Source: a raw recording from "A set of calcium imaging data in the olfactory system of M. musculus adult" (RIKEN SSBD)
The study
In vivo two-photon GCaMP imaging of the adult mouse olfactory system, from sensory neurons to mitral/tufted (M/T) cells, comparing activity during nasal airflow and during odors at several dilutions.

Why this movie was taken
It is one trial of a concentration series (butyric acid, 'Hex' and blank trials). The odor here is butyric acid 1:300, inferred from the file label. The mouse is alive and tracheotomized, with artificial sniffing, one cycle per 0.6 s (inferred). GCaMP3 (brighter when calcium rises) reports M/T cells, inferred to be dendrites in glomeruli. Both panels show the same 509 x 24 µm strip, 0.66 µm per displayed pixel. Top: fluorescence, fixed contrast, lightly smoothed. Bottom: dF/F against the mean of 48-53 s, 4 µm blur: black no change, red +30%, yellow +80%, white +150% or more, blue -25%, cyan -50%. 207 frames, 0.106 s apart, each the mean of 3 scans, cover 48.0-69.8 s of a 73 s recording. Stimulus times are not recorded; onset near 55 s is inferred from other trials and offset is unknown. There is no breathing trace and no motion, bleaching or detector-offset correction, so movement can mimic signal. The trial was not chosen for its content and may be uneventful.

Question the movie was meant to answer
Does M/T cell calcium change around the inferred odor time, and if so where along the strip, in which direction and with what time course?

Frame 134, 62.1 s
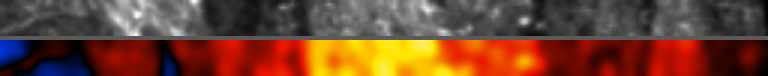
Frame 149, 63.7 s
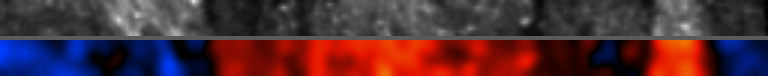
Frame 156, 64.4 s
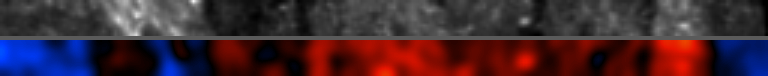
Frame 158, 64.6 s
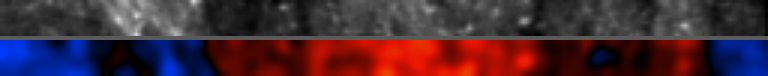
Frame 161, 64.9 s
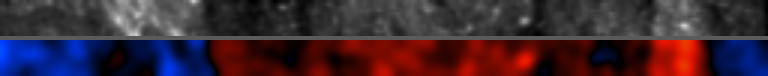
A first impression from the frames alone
Airflow rhythm nearly disappears after odor, then returns at its old phase. The tufts burst on every sniff through odor, collapse between 61.2 and 62.0 s, and settle near −15%. Per the notes, their ripple is about 1% against 6-7% before odor, and it recovers to about 4% at the same phase. Joint loss of mean and rhythm is what removal of a tonic airflow drive would give, so −15% may be the calcium floor without that drive. Inference: the abrupt change from strong bursting to silence could be receptor desensitization to airflow or lasting presynaptic inhibition.

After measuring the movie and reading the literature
Sniff rhythm nearly vanishes after odor, then regrows
In one patch of the mouse olfactory bulb, in one trial, the small calcium pulse that normally follows every puff of nasal air almost disappeared for a few seconds after a strong odor response, then partly regrew with nearly its old timing while average calcium stayed low and other patches kept pulsing.

What could not be tested comes first: there is no airflow-off trial, no second butyric trial, no axon-terminal or structural channel, and no data after 69.8 s. What follows is one region in one trial.

Region A, at the left end (inferred to be one glomerulus), follows every artificial sniff before odor, with an amplitude of 6.4%. During butyric acid its pulse reaches 20.1% on a mean rise of 58%. Within about a second of the apparent odor end it falls to about -14% with a 1.0% pulse, a little above off-frequency noise. The first reader's numbers are right.

Airflow had not stopped: regions H and D pulse at 12.6 and 7.9% in the same seconds. Lateral shifts are below half a pixel and A's texture is kept. All three Hex trials suppress the same region during odor, without exciting it, to -19, -14 and -12% with pulses of 1.6, 2.3 and 2.6%. It recovers soon after odor ends; after butyric acid it stays low for seconds. Low mean and weak rhythm therefore belong together in this tissue, which supports part of the reader's interpretation.

It is not a general consequence of excitation. Of 29 excited region-trials, 8 undershoot and 2 also lose half their rhythm, both in this movie, one of them with almost no rhythm to lose. Nor does the strip return to its old phase: B and C reverse and stay changed.

Recovery is partial. Pulses regrow from 1.5 to 9.3% peak to peak, against 13.2% before, within about 25° of the old phase. The mean lags: -12.8% when proportional recovery predicts -6.8 to -9.3%. That hints at a separately suppressed tonic level, but falling out-of-focus light beside A (px 88-104, +2 to -10%) and in dim strips could hide part of a mean recovery. Steady troughs suggest a floor; Hex100 goes lower, so it is not shown to be the no-airflow level.

Processing: frames average three scans at 0.106 s, about 5.7 per sniff, so the rhythm is not an alias, though peaks are blunted equally throughout. Averaging over A mixes processes, but three sub-strips show the same loss and regrowth. Gamma, black level and the 48-53 s baseline affect percentages, not the ratio of rhythms. The single plane leaves axial drift open, and the excerpt hides the end of recovery.

Post-odor states opposite to the odor response are known in mouse M/T glomeruli (PMC13066794). The new part is the loss and near-phase regrowth of the airflow rhythm, unless the unread source paper, probably Iwata et al. 2017, shows it. Cause is untested: receptor adaptation, inhibition and after-hyperpolarization remain open.

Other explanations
1. Axial drift, bleaching or haze as the whole cause: about 8%. Against: 1-s fall at odor end, texture kept, sub-pixel shifts, H and D pulsing. For a partial contribution: texture correlation dipped to 0.88; px 88-104, B and C sink late (B -11%, C -19%); gap strips fall. They could explain the 4-6% gap between expected and observed late mean.
2. Global airflow failure: <3%. H, D and F keep pulsing.
3. Receptor adaptation to airflow (possible site within the best explanation): about 30%. For: follows strong excitation only; gradual regrowth; habituation is mainly peripheral in PMC4585128. Against: bursts undiminished until the last odor sniff (39.0±0.9%); strongly excited H does not lose its rhythm.
4. Lasting bulbar or presynaptic inhibition, or M/T after-hyperpolarization (possible site): about 40%. For: Hex suppresses A without exciting it; PMC13066794 argues sensory adaptation alone cannot explain OFF inversion. Against: Hex suppression lifts within about 1-1.5 s, so a seconds-long inhibition needs another reason.
5. Residual odor acting as an inhibitor during washout: about 10%; no odor trace.
6. Returning ripple bled from elsewhere: about 5%. Bright neighbours B and C correlate negatively with A (-0.47, -0.26); distant D and F positively (0.84, 0.95), expected from shared sniff timing.

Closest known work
- PMC13066794 (opened), nearest: mouse M/T glomerular dendrites imaged by two-photon, 5-s odors; OFF responses are inverted relative to ON and persist for seconds. Same: post-odor state opposite to the excitation. Left as new here: the airflow rhythm is lost and partly regrows near its old phase, in one region of one trial. Passages read do not follow sniff rhythm.
- PMC13116878 (opened): nostril plugging lowers basal glomerular calcium signal without silencing any glomerulus. Supports airflow drive of the mean; no post-odor rhythm.
- PMC4585128 (opened): mainly peripheral habituation after 30-s odor, recovering over minutes; odor tests, not airflow rhythm.
- PMC8059884 (opened): M/T suppression often with reduced glutamate input; during odor.
- PMC6597857 (opened): artificial inhalation, MTC suppression including to clean air; no such post-odor loss in passages read.
- PMC7378796 (opened): respiration locking in OSNs and M/T cells.
- PMC7335155 (opened): odor antagonism in OSNs.
- PMC4672005 (opened): adaptation of MTC odor responses.
- Iwata 2017: not available, not opened.

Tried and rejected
- Global airflow loss: rejected.
- Lateral motion: too small; the same measure does find the 0.5-px B/C drift.
- Noise as source of the 1% ripple: off-frequency fits are lower.
- General rule 'excitation leads to rhythm loss': rejected, 2 of 29 excited region-trials, both in this movie.
- General rule 'suppression removes rhythm': 3 of 4 suppressed region-trials, all three being A; blank G kept 4.2 of 7.0%.
- Return to old phase across the strip: rejected, B and C do not.
- Haze as cause of the late low mean: tested, not excluded.
- Cross-trial texture comparison: uninformative because fields are offset by 8-11 px; the aligned re-measurement gave the same Hex values within 2%.
- Unexplained, against a clean control: the blank itself excites B and C by 17% and suppresses G by 11% at 55-61 s, so the blank is not stimulus-free, though A is unaffected.

